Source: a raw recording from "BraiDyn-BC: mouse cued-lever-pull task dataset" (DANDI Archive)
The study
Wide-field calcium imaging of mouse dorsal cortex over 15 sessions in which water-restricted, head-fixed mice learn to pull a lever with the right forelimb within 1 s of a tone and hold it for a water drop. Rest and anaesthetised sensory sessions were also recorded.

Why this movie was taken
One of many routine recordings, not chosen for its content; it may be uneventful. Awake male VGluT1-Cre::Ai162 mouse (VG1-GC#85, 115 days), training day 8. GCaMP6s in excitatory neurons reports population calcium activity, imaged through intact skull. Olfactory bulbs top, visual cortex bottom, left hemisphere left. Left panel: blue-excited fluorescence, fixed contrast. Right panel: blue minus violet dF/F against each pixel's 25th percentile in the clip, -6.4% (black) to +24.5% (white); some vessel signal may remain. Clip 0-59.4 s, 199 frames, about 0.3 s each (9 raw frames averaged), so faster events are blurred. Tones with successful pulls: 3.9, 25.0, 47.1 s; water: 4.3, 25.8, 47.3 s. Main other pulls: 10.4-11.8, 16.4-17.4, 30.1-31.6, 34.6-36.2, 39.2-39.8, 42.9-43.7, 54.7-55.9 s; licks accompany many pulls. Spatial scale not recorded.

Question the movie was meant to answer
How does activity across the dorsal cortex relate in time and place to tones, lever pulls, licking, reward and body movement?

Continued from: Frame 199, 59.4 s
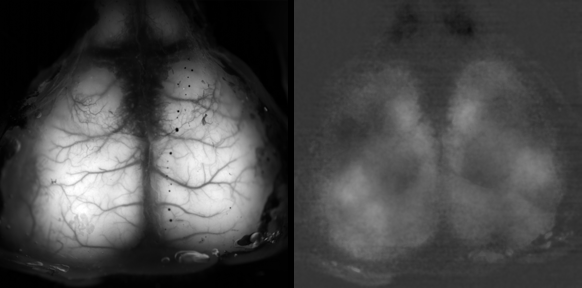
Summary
Excitatory neurons across the dorsal cortex worked as a few bilateral networks that took turns, with GCaMP6s reporting their pooled firing after a lag. Limb and face sensorimotor cortex was active at 0.0 s, then fell quiet. Around the successful pulls that followed the tones at 3.9, 25.0 and 47.1 s, limb, face and often visual cortex rose. Limb activity then lasted as long as the mouse kept working the lever (to 7.5, 27.7 and 51.4 s), shifting into the hindlimb/trunk maps and right forelimb cortex. Uncued pulls recruited similar maps. Bout length followed lever use, not reward: after every bout, limb signal fell below baseline 1.0-1.9 s after the last lever movement, including the long unrewarded bout that began at 16.4 s and included pulls up to 21.5 s. Frontal-face cortex was often last to fade, usually after lick contacts had stopped (12.6, 37.5, 45.0 s). Recovery commonly ran through medial frontal, probable barrel and retrosplenial cortex while hindlimb/trunk cortex stayed dim (38.4, 46.2, 59.4 s). The olfactory bulbs often rose late and outlasted cortex.

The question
Partly answered. Limb activity closely tracks body movement: over 2 s bins, forelimb and hindlimb signals follow the load sensor (rank correlation 0.90 and 0.87), medial frontal cortex hardly does (0.33). Pulls reliably coincide with bilateral limb and face activation (4.5, 17.1, 39.6, 47.7 s). A compact left forelimb peak, expected for the right limb, is clear mainly near onset (4.5, 35.4, 47.7 s); during longer pulls the right map usually exceeds it, perhaps with left-limb bracing. Medial frontal cortex rose before most uncued pulls but not before the one at 16.4 s, and at 46.2 s it fired and died away before the tone and pull, so preparation is unproven. Tone, licking and water cannot be separated: they fall within about a second of each other or of pulls, and only three trials were rewarded. Residual blood signal, seen as vessel outlines, contaminates some onset frames; no sideways brain shift is measurable.

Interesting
1. The medial frontal-barrel-retrosplenial network and the limb network tend to take turns; relative to the average map, 59.4 s partly inverts 0.0 s (correlation -0.6). Medial frontal and barrel signals rise together (0.76), but medial frontal and hindlimb signals oppose each other only after the shared cortical signal is removed. This could be switching between whisking and limb movement, or intrinsic dynamics. Confidence is moderate for the alternation, low for its cause. Track whiskers and paws, then test whether it survives whisker trimming.

2. The olfactory bulbs lag limb cortex by about 0.6 s, stay bright in lulls (12.6, 45.0 s) and dip as cortex recovers (59.4 s). Sniffing after movement could drive this, though 47.7 s is an exception, and on training day 2 of this mouse the lag was only 0-0.3 s. Confidence is moderate for the timing here, low for sniffing. Record respiration, and block the nostrils.

3. Widespread lulls follow most bouts, when the body is nearly still. They could reflect inhibition or lost movement and arousal drive. Blue fluorescence falls 3-5% in the deepest ones while the violet-derived estimate changes by about 1% or less, so blood signal is an unlikely main cause, although the 25th-percentile baseline guarantees some negative values. Compare GFP-only mice, pupil size and electrical recordings.

